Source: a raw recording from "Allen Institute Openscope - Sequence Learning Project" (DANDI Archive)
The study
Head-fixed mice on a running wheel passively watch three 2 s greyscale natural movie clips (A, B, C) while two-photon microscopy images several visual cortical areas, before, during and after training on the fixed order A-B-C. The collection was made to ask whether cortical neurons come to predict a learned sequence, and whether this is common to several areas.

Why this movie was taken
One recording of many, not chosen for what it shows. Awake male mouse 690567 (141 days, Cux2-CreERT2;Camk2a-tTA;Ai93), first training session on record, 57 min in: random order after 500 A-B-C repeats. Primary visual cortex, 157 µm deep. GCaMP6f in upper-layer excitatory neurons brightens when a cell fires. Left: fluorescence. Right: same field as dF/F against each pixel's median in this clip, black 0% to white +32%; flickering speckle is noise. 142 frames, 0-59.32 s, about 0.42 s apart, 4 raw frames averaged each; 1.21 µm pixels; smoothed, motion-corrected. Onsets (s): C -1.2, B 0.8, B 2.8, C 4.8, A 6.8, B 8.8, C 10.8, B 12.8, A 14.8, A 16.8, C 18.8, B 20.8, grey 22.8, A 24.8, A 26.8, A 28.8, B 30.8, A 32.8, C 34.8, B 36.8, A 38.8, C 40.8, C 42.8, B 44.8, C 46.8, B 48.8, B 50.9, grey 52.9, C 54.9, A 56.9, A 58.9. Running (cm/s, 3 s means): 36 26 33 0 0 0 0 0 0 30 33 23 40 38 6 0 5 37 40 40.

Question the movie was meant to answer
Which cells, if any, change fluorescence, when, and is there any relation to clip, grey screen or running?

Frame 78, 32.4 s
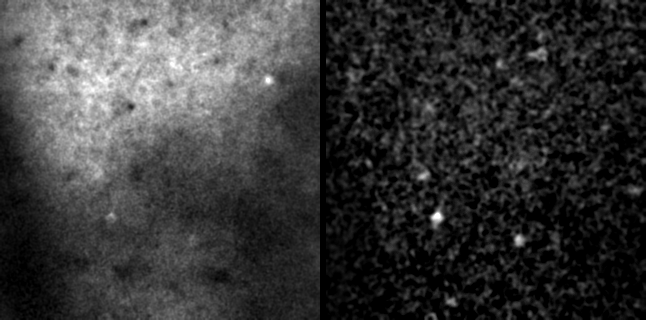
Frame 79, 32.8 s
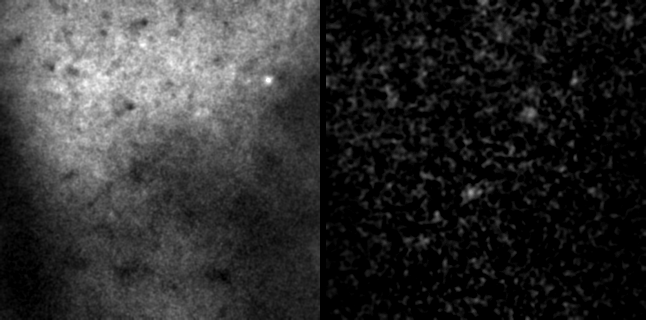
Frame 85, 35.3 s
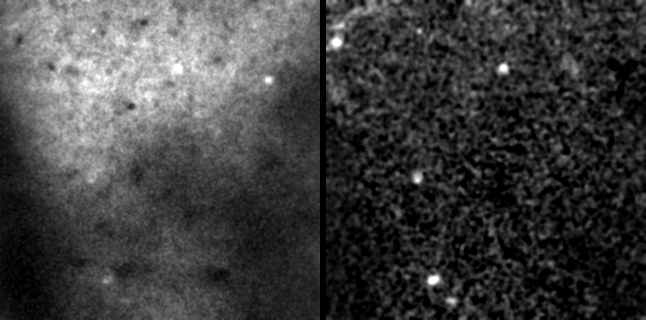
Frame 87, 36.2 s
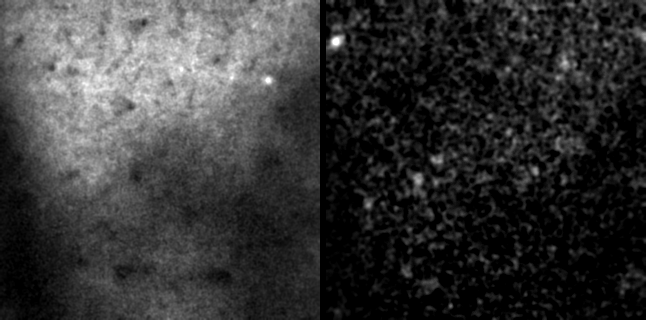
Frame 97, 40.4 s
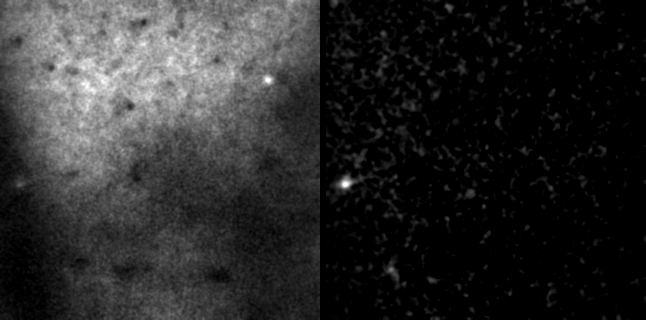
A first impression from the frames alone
A small C ensemble seen only when C followed A, the transition that skips the trained B. Seen: the corner neuron is strong at 35.3-36.2 s and again at 42.1 s, with the same weaker lower cell at 36.2 and 42.1 s. Both Cs directly followed A while the mouse ran. In the frames shown, the corner neuron is absent in Cs after B (5.0, 6.7, 11.8, 47.1, 48.0 s), after C (43.8 s) and after grey (55.5, 56.8 s). It is also absent in the A-to-C trial at rest (20.2 s). Known: in A-B-C training, C straight after A violates the learned order. Inference: this could be a context or mismatch response, perhaps helped by running, and is the best local candidate for the study's main question. It was picked after looking: two responding Cs out of eight would both fall among the three A-to-C trials by chance about 1 time in 9. Running alone does not explain it, since C after grey at full running does not show it.

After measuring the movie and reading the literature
Neuron answering clip C in two of eight
In mouse visual cortex, one clear neuron and two others lit up about a second into clip C on two of its eight full showings, both after clip A while the mouse ran, but these are too few to tell a broken-sequence signal from a cell that simply skips most showings.

The decisive tests cannot be made here: there is no clip from before training, no eye position, and one minute of a random block. What follows therefore describes three cells, not a mechanism.

The pixels bear out what the first reader saw. A soma-sized spot at the upper left margin brightens by 33% at 35.8 s and 34% at 41.7 s, about a second into clip C, and stays within 2.6% at the six other full Cs. A weaker lower cell does the same at 10% and 12%, and a third cell, missed by the reader, at 28% and 15%. The close neighbour fired once. The image moved by at most 0.2 pixel, field brightness was unchanged at 41.7 s, and the cells were not saturated. This is neural activity locked to a moment in C.

That order matters is not shown. Only three Cs followed A, and the one at rest evoked nothing. Two responding Cs of eight would both follow A by chance in 0.107 of cases, or 0.167 among the four running Cs, before the search over cells. Across all cells, a shared preceding clip did not make repeats more alike (p=0.27). Other C cells fired after A and after grey. In strict A-B-C order, in another mouse and area, two cells answered just 2 of 10 identical Cs, so silence needs no change of context.

Some results lean the other way. Among running trials alone, same-predecessor repeats were more alike here (p=0.044), though removing the reader's own pair leaves 0.293 against 0.240; the same test was negative in two other sessions of this mouse. Small whole-field hints appeared in two other movies. The corner cell, pooled over three sessions, answered 4 of 5 running Cs after A and 1 of 5 others, p=0.10, or 3 and 1 at a stricter cut, p=0.26. The single other event, after B, was its largest in the latest session but lay about 3 pixels off the expected site. Running state mattered for similarity in one of three movies, so it is only a possible contributor.

No paper from this dataset was found. The nearest, training ABCD and testing ACBD in V1 layer 2/3, found no significant substitution response (PMC10849505). Brief natural-movie episodes with stable timing and variable gain are known there (PMC8397750).

I infer ordinary sparse, clip-selective responses, about 78%; a history effect about 14%; a true mismatch signal about 5%.

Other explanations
1. Mismatch response to C skipping B (about 5%). For: three cells at both running A-to-C trials. Against: silent in the A-to-C trial at rest, possible after-B event in the later session, and A-to-C is an ordinary transition in random blocks. Needed and missing: the pre-training session.
2. A-to-C history effect without violation, such as adaptation (about 14%). For: running-only test p=0.044 in this movie; corner cell over three sessions, running Cs, 4 of 5 after A and 1 of 5 otherwise at z above 3.5. Against: p=0.10 and the cut was set afterwards; at z above 4 it is 3 of 5 and 1 of 5, p=0.26; without the discovery movie 2 of 3 against 1 of 3; running-only test negative in rec_16015474 (p=0.48, 6 pairs) and rec_16015506 (p=0.27, 71 pairs).
3. Clip-A offset response. Against: running A-to-B at 30.8 s gives no corner event.
4. Running alone. Against: running Cs at 4.8 and 54.9 s give nothing.
5. Motion, focus, brightness or edge artefact (about 1%). Against: checks. The 35.8 s event coincides with a bright, less correlated frame, but the 41.7 s event does not.

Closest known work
PMC10849505 (Knudstrup, Martinez and Gavornik; passages opened) is the nearest: mouse V1 layer 2/3 two-photon imaging, trained on ABCD, tested with ACBD, so C straight after A. It found no significant substitution response and no separate substitution-error population. Differs: gratings, many cells before and after four training days.
PMC8397750 (Xia et al.; passages opened): V1 layer 2/3 responses to repeated natural movie clips are sparse episodes, precise in time, variable in gain. Same as the fixed latency and unreliable amplitude here. Differs: GCaMP6s, fluctuation mainly week to week, no sequence order.
PMC9981605 (passages opened): enhanced gain to unexpected gratings in V1, the closest support for the mismatch view; grating rotation, not natural clips.
PMC8967903 (abstract only): running changes visual responses across mouse visual areas.
Left as new: only the description of three cells in this recording.

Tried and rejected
Shift, focus, brightness and display saturation as causes: rejected. Averaging four frames and 59 s excerpting cannot make a soma-shaped event, but they hide its fine timing, and the excerpt with its after-the-fact choice could by itself make an A-only pattern. dF/F against the clip median flatters rare events and says nothing of a cell's usual rate.
Close neighbour as a member: rejected.
Predecessor effect in the whole field, all states: rec_16015458 p=0.27 and 0.56; rec_16015474 p=0.030, or 0.054 without early frames; rec_16015506 p=0.42 and 0.47; rec_16015068 p=0.028; rec_16014746 p=0.74 with 13 cells. Thus small positive hints in two other movies. Pairs are not independent and calcium left from the previous clip can mimic it, so no effect is claimed or excluded.
My first claim that running state has a large influence: withdrawn as general, since it appears in one of three movies.
Chance: both of two responding Cs among three A-to-C trials of eight 0.107; among four running Cs 0.167, before the search over cells.
Cross-session events are weak and focus differs (157, 161, 169 um), so absence there says little.

